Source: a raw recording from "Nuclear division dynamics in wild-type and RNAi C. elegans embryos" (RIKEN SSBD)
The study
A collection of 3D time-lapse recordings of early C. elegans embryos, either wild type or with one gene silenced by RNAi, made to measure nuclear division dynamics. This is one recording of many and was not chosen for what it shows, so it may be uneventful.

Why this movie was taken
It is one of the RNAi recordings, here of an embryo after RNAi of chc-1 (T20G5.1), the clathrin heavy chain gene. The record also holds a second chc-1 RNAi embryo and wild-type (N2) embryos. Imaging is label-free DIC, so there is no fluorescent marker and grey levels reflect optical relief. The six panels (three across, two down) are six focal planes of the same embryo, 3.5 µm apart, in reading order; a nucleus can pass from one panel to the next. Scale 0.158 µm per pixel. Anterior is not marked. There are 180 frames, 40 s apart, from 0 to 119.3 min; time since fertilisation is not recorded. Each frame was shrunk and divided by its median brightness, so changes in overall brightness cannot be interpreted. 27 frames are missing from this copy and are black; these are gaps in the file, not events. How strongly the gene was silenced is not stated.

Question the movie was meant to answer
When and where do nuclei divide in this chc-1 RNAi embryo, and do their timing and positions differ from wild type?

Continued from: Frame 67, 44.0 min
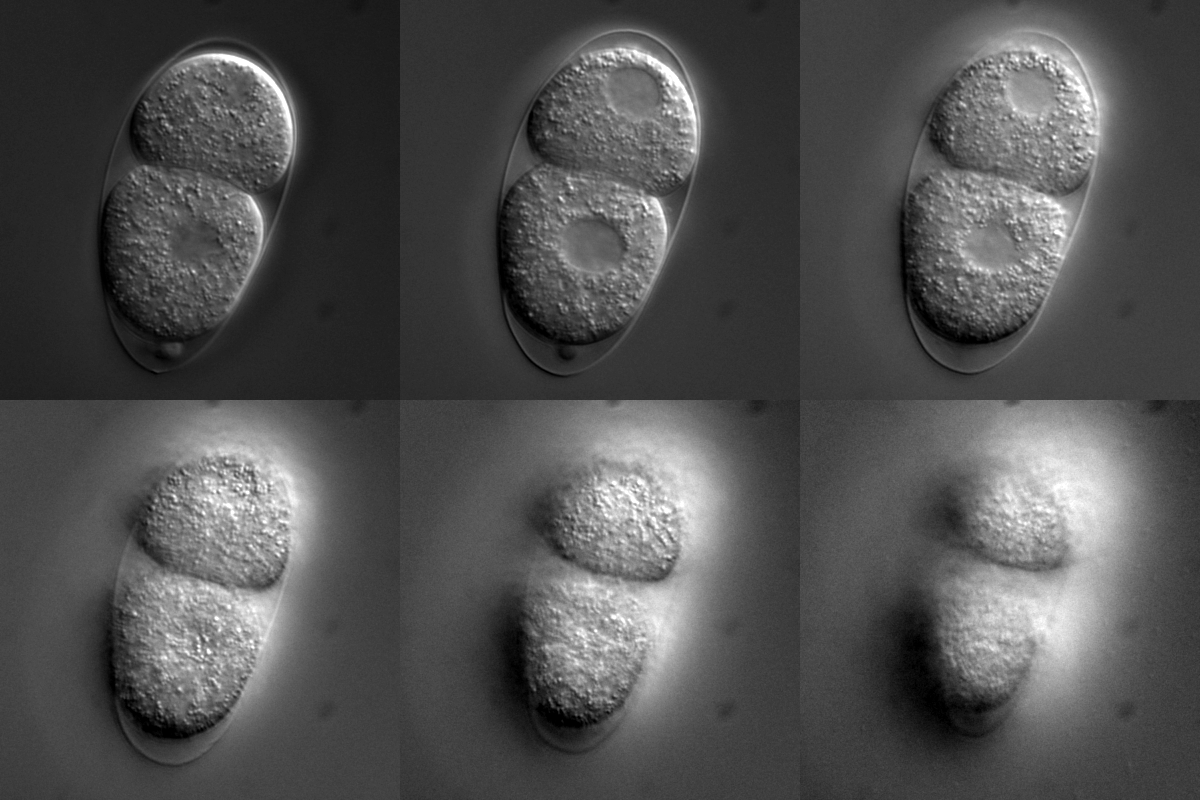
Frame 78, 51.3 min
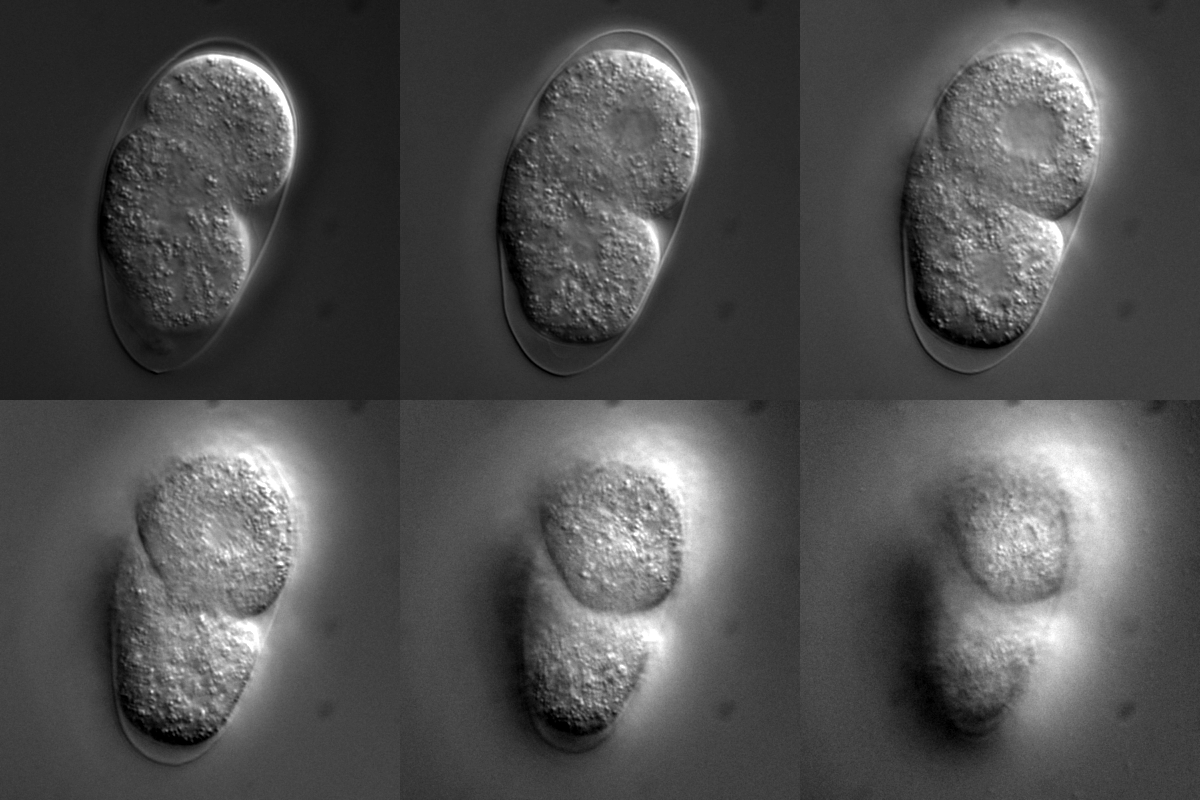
AB has entered mitosis ahead of P1 and is now strongly reshaping, probably in anaphase. Its nucleus shrinks and loses its sharp rim from 46.7 to 48.7 min, so envelope breakdown probably falls around 48–49 min. By 51.3 min only irregular granule-poor areas remain, while P1 still has a nuclear disc. AB-first division is also the wild-type order.

AB has lengthened obliquely and pushed along one flank of P1, while P1 bulges on the opposite side. In wild type, the AB spindle elongates across a tight eggshell and skews, sending ABp posteriorly; that is probably starting here, though no furrow through AB is clear. The AB–P1 boundary blurs in the first planes but stays sharp deeper, so a tilted interface is likelier than fusion. The polar-body candidate also fades from its former position, so some rolling is possible.

P1's nucleus leaves the posterior cortex by 48.0 min and moves toward mid-cell, making its earlier displacement transient. Dynein-driven centring or rotation of its centrosomes probably moves it.

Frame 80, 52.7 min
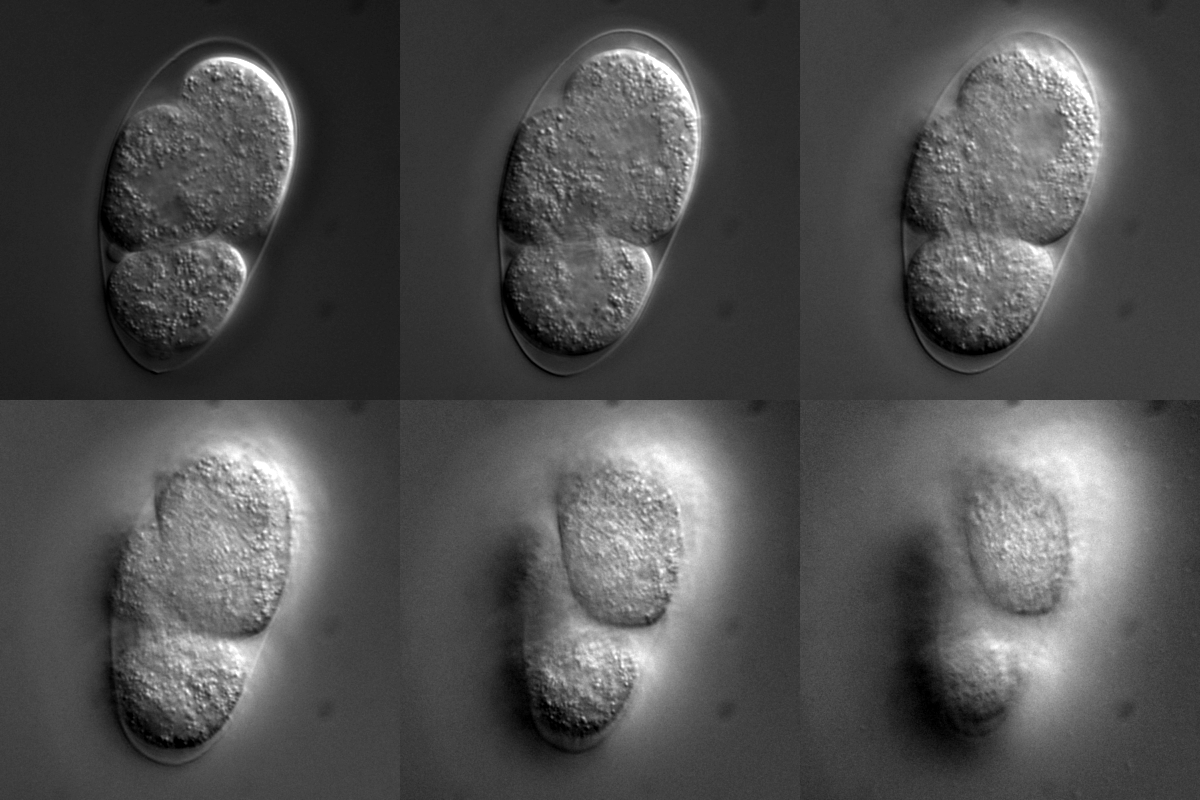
AB is now in cytokinesis, which confirms its anaphase. Within about 1.3 min a furrow has cut across it at the old waist. One daughter rounds up at the anterior end (probably ABa), while the other lies along P1's flank (probably ABp). The cut looks complete in the first plane, but in the second and third planes fine streaks cross the narrow neck between the daughters. These are probably midzone microtubules and cytoplasm still linking them. Granule-poor patches on either side probably mark the separated asters; neither daughter yet has a clear nucleus.

ABp's wedging against P1 follows the skewed division seen in wild type, where the tight eggshell deflects the elongating spindle. P1 has become longer and narrower in the deeper planes, probably squeezed by ABp, although its own mitotic shape change may contribute. Its nuclear disc has lost definition, so P1 is probably entering mitosis, near envelope breakdown. An AB lead of a few minutes is also typical of wild type. The ABp–P1 boundary remains indistinct in the first planes but clear deeper.

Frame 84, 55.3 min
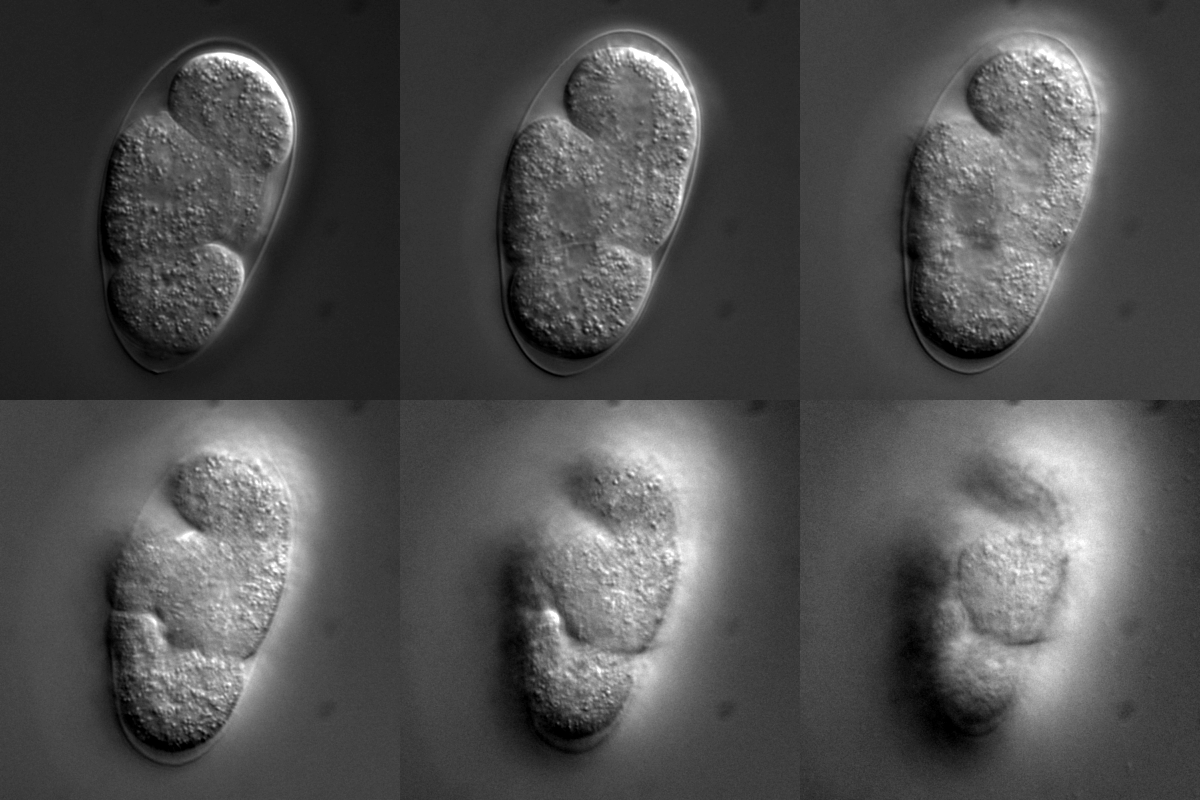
P1 has now entered cytokinesis, taking the embryo from three cells toward four. Its side next to ABp begins to indent around 54.7 min. By 55.3 min a deep furrow cuts off a rounded cell at the posterior pole, probably P2. The other daughter, probably EMS, rounds up in the deeper planes. In the second and third planes cytoplasm still looks continuous along the opposite flank, so the actomyosin ring is closing eccentrically and division is unfinished.

P1's furrow follows AB's by roughly 2–3 min, preserving the AB-first asynchrony. P1 was therefore probably already past envelope breakdown at 52.7 min.

ABp has begun rebuilding its nucleus: a smooth disc appears near the ABa boundary from 53.3 min and lies nearer mid-cell by 55.3 min. ABa's nucleus is less certain; its granule-poor patch may be aster or nucleus. ABa also pushes a lobe along EMS's flank in deeper planes. With ABp above EMS, this resembles the wild-type rhomboid arrangement seen obliquely, probably shaped by shell confinement and cell contacts.

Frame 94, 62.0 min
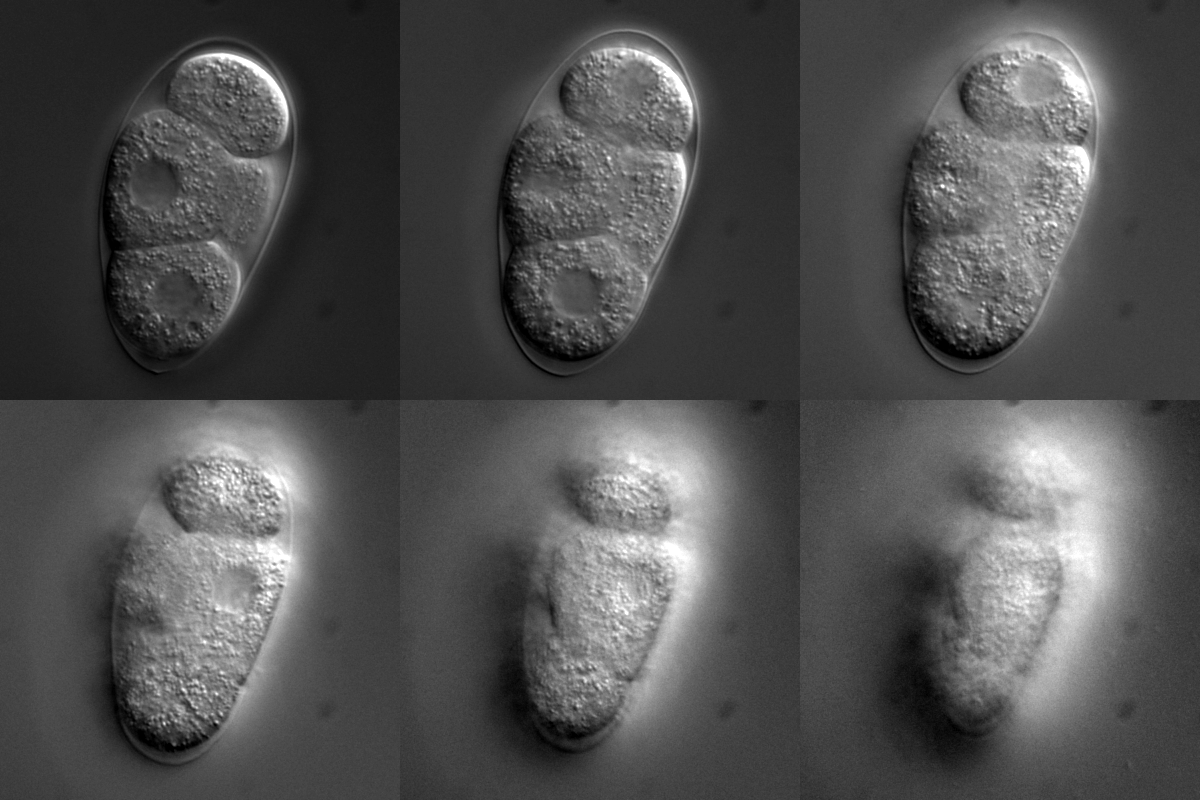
The embryo has completed its second round of division and reached four cells, all apparently back in interphase. P1's open flank had closed by 58.0 min, separating P2 at the posterior pole from EMS; the exact closing moment falls in the gap between frames after 56.0 min. Smooth nuclear discs then become distinct in all four cells, as envelopes reform, import protein and chromatin decondenses.

The nuclei move away from the recent cleavage planes. ABa's nucleus starts near ABp and is central and nearer the first plane by 62.0 min, while EMS's leaves the P2 side and settles deeper. Dynein pulling on centrosomal microtubules probably contributes, though shifting cells also carry nuclei.

EMS stretches along ABa's flank beneath ABp, completing a tilted rhomboid with ABa and P2 at the ends. P2 appears to touch both ABp and EMS, the contacts used for Notch and Wnt signalling in wild type (PMC7972452). Signalling itself is invisible here, so normal packing does not show that clathrin-dependent signalling survives.

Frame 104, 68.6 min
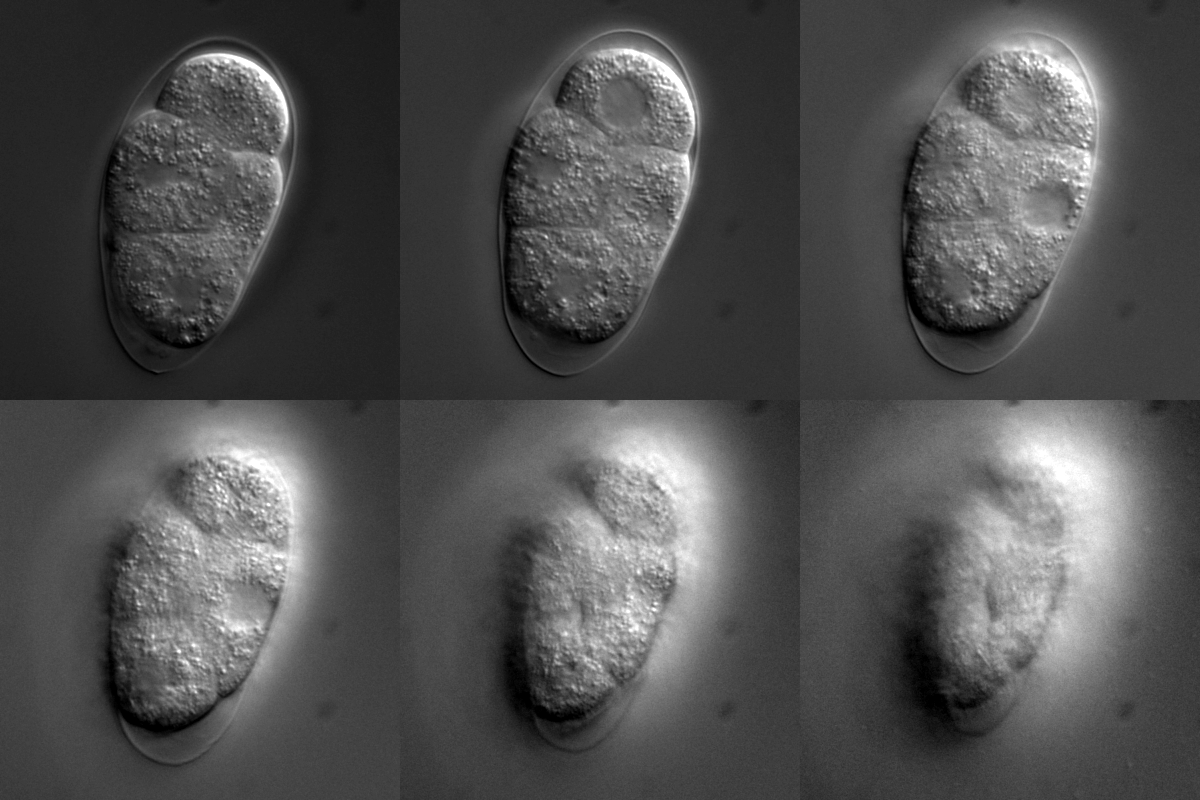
ABa and ABp are entering mitosis almost together, while EMS and P2 remain in interphase or prophase. ABa's nuclear disc shrinks and blurs by 66.6 min; ABp's loses its rim at 66.6–67.3 min. By 68.6 min both hold only vague granule-poor patches and neither has a furrow, so envelope breakdown probably falls around 66–68 min, with spindle assembly following. EMS and P2 keep clear nuclei, preserving the wild-type order in which AB daughters lead; this argues against a gross loss of cell-cycle asynchrony after chc-1 RNAi.

Between 67.3 and 68.6 min the embryo abruptly rolls about its long axis. EMS's nucleus rises about one plane while ABp's surface reaches deeper on the opposite flank, and P2 shifts too. This coordinated motion fits rolling inside the shell better than separate nuclear migration. ABa also withdraws progressively from the anterior shell, probably through mitotic rounding and cell rearrangement, though cortical tension is not measured here.

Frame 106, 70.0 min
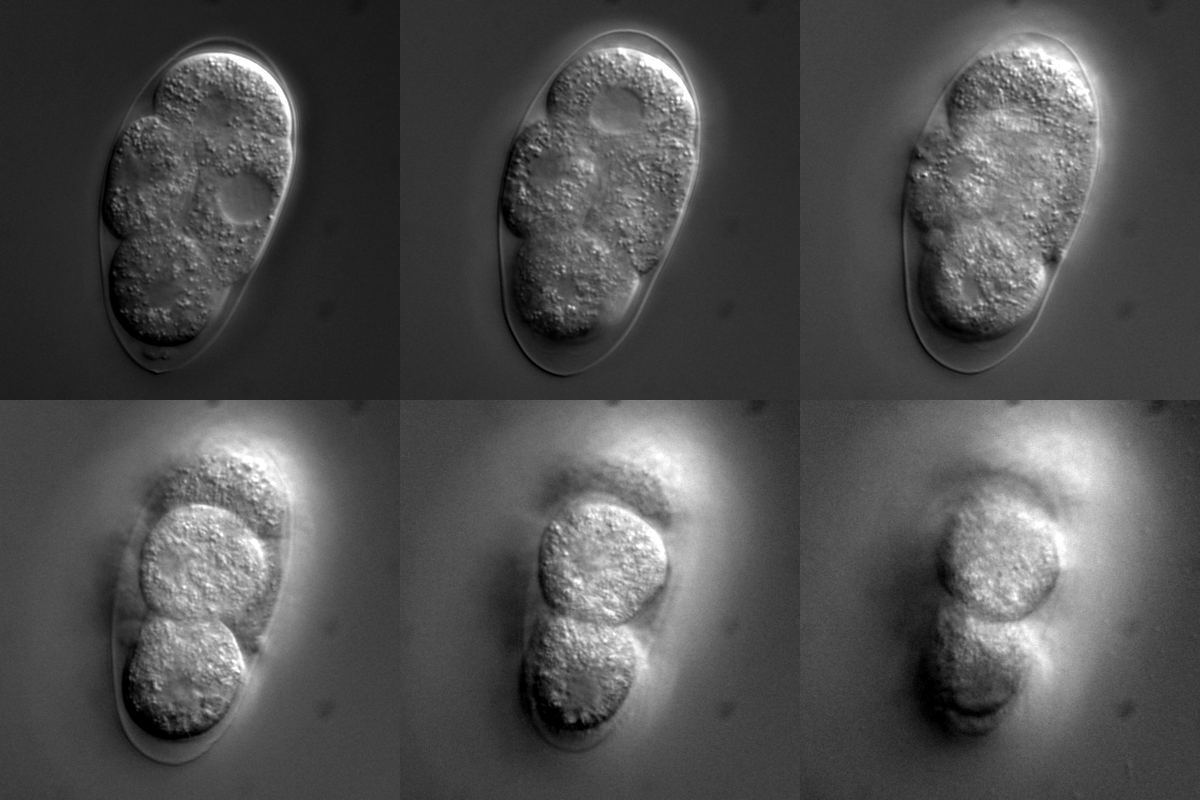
ABa and ABp are now dividing together, taking the embryo toward six cells, while EMS and P2 keep clear nuclei. ABp has separated into a cell at the flank in the first planes and a rounded cell in the deepest three. ABa likewise spans a superficial lobe and a deeper, rounded one, but its cleavage lies nearly in the focal plane, so completion is uncertain. Streaks around a granule-poor patch between them are probably spindle or aster microtubules. Daughters stacked in depth show that both spindles lay across the long axis, as in wild type.

The two AB cells reach cytokinesis about 17 min after AB's, still nearly synchronous with each other and ahead of EMS and P2, so lineage timing remains ordered after chc-1 RNAi.

The roll also continues: EMS's nucleus rises about two more planes, to the first. Elongating AB spindles confined by the shell probably push the cells around. The EMS–P2 boundary blurs, more likely through tilt than fusion.

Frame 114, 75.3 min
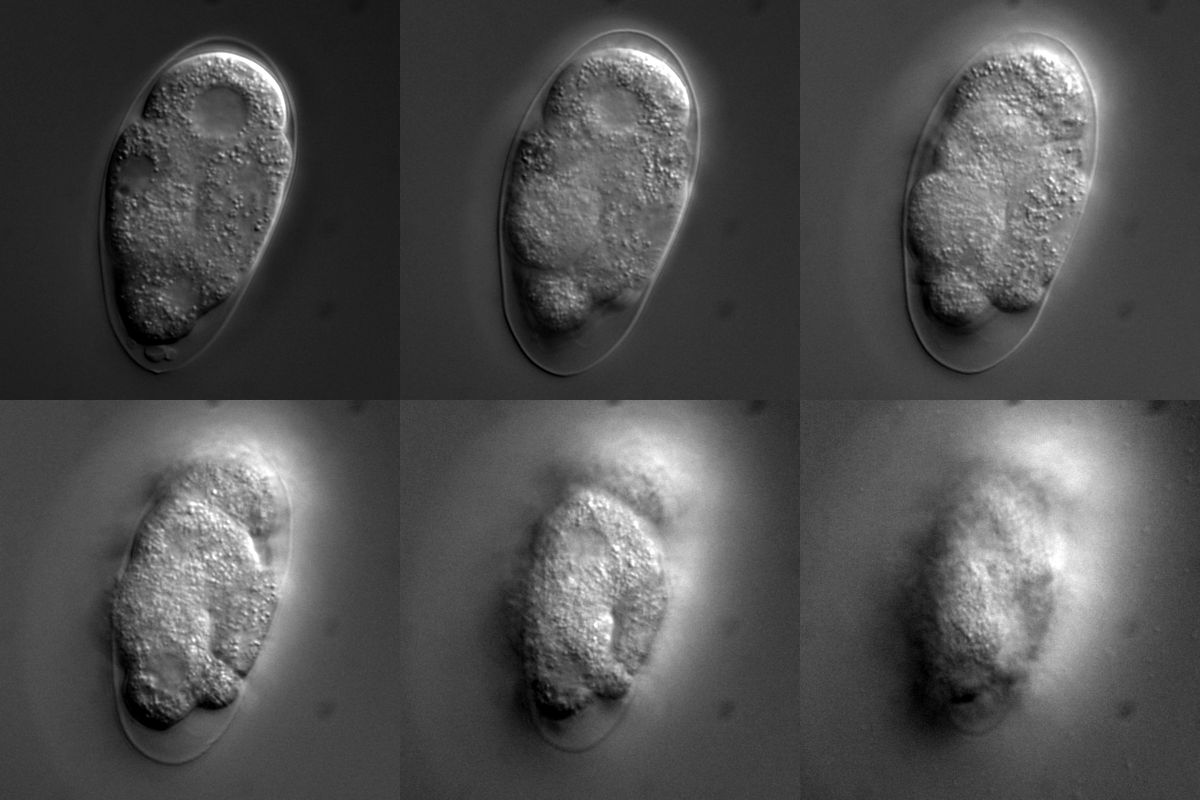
The four AB granddaughters are rebuilding nuclei and packing together, while EMS probably enters mitosis next. Smooth discs sharpen in the ABp daughter at the flank from 72.0 min, and in ABa territory both near the first plane and deeper. This supports ABa having completed its division across the focal planes.

EMS's nucleus blurs and contracts by 72.0 min, persists at 73.3 min and is no longer distinct at 74.6 min. Envelope breakdown near 74 min is likely, although tilting could hide it. P2 keeps a clear nucleus that shifts toward the first plane. AB daughters before EMS before P2 is the wild-type order, so lineage timing still looks intact after chc-1 RNAi.

Between 72.0 and 73.3 min the two deep, rounded AB daughters flatten against each other, probably because mitotic tension falls and adhesion spreads their contacts. By 75.3 min two lobes indent the anterior end and a fine-textured cell bulges along one flank. Their identities are uncertain, and no EMS furrow is clear.

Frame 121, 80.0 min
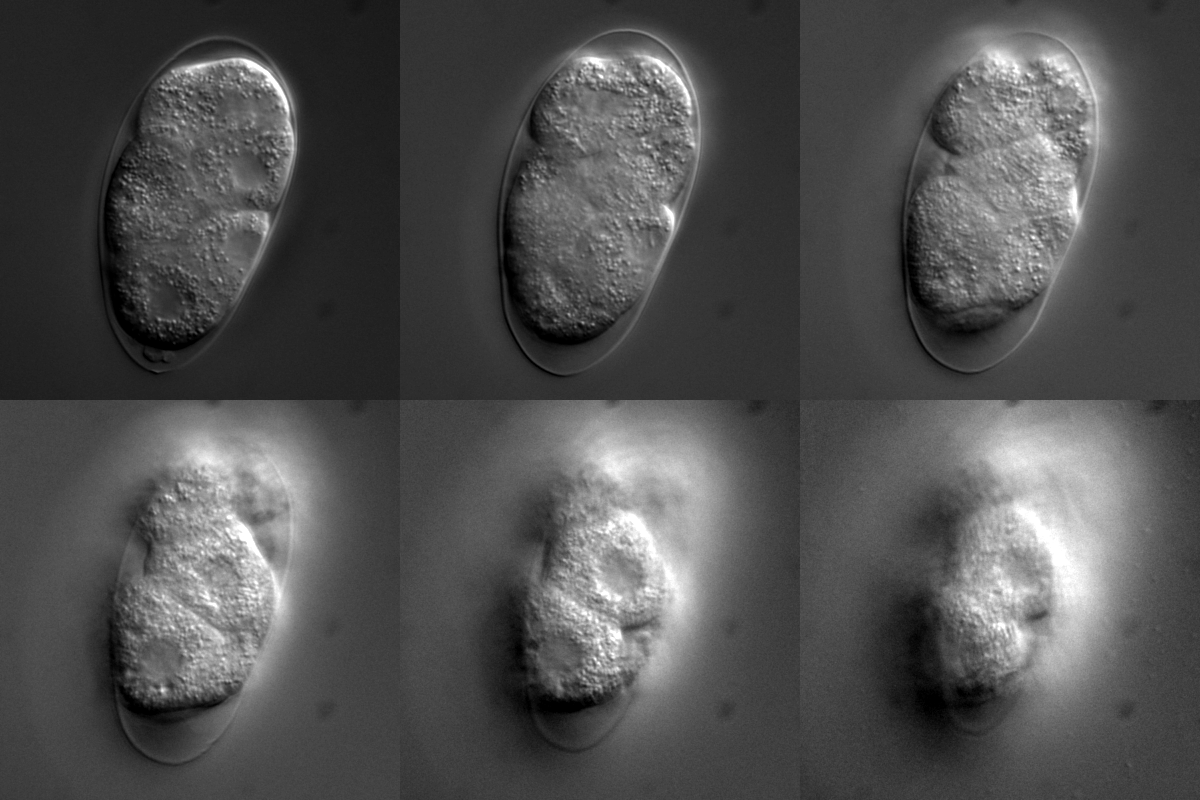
EMS has divided, and P2 has entered mitosis behind it and is probably beginning to divide by 80.0 min. A cleft opens at mid-length along EMS's flank from 76.0 min, about two minutes after its nucleus was lost. By 76.6-77.3 min a new, small smooth disc lies on each side of the cleft within the former EMS territory, and both enlarge. AB granddaughter nuclei had already re-formed several minutes earlier, so EMS cytokinesis is the better explanation than AB cells sliding past each other. The disc next to P2 is then probably E's and the more anterior one MS's.

P2's nucleus fades from about 76.6 min and is no longer a clear disc by 78.6 min, when a transverse granule-poor area probably marks spindle and asters. By 80.0 min P2 has widened and its posterior surface is newly indented, with two lobes in the second and third planes. This suggests an early furrow, not completed cytokinesis.

The other cells repack strongly, the two anterior lobes merging into one smooth contour by about 77.3 min. In deeper planes two large interphase nuclei sharpen on either side of an oblique boundary; these are probably AB granddaughters. EMS-before-P2 order and nuclear rebuilding therefore continue after chc-1 RNAi.

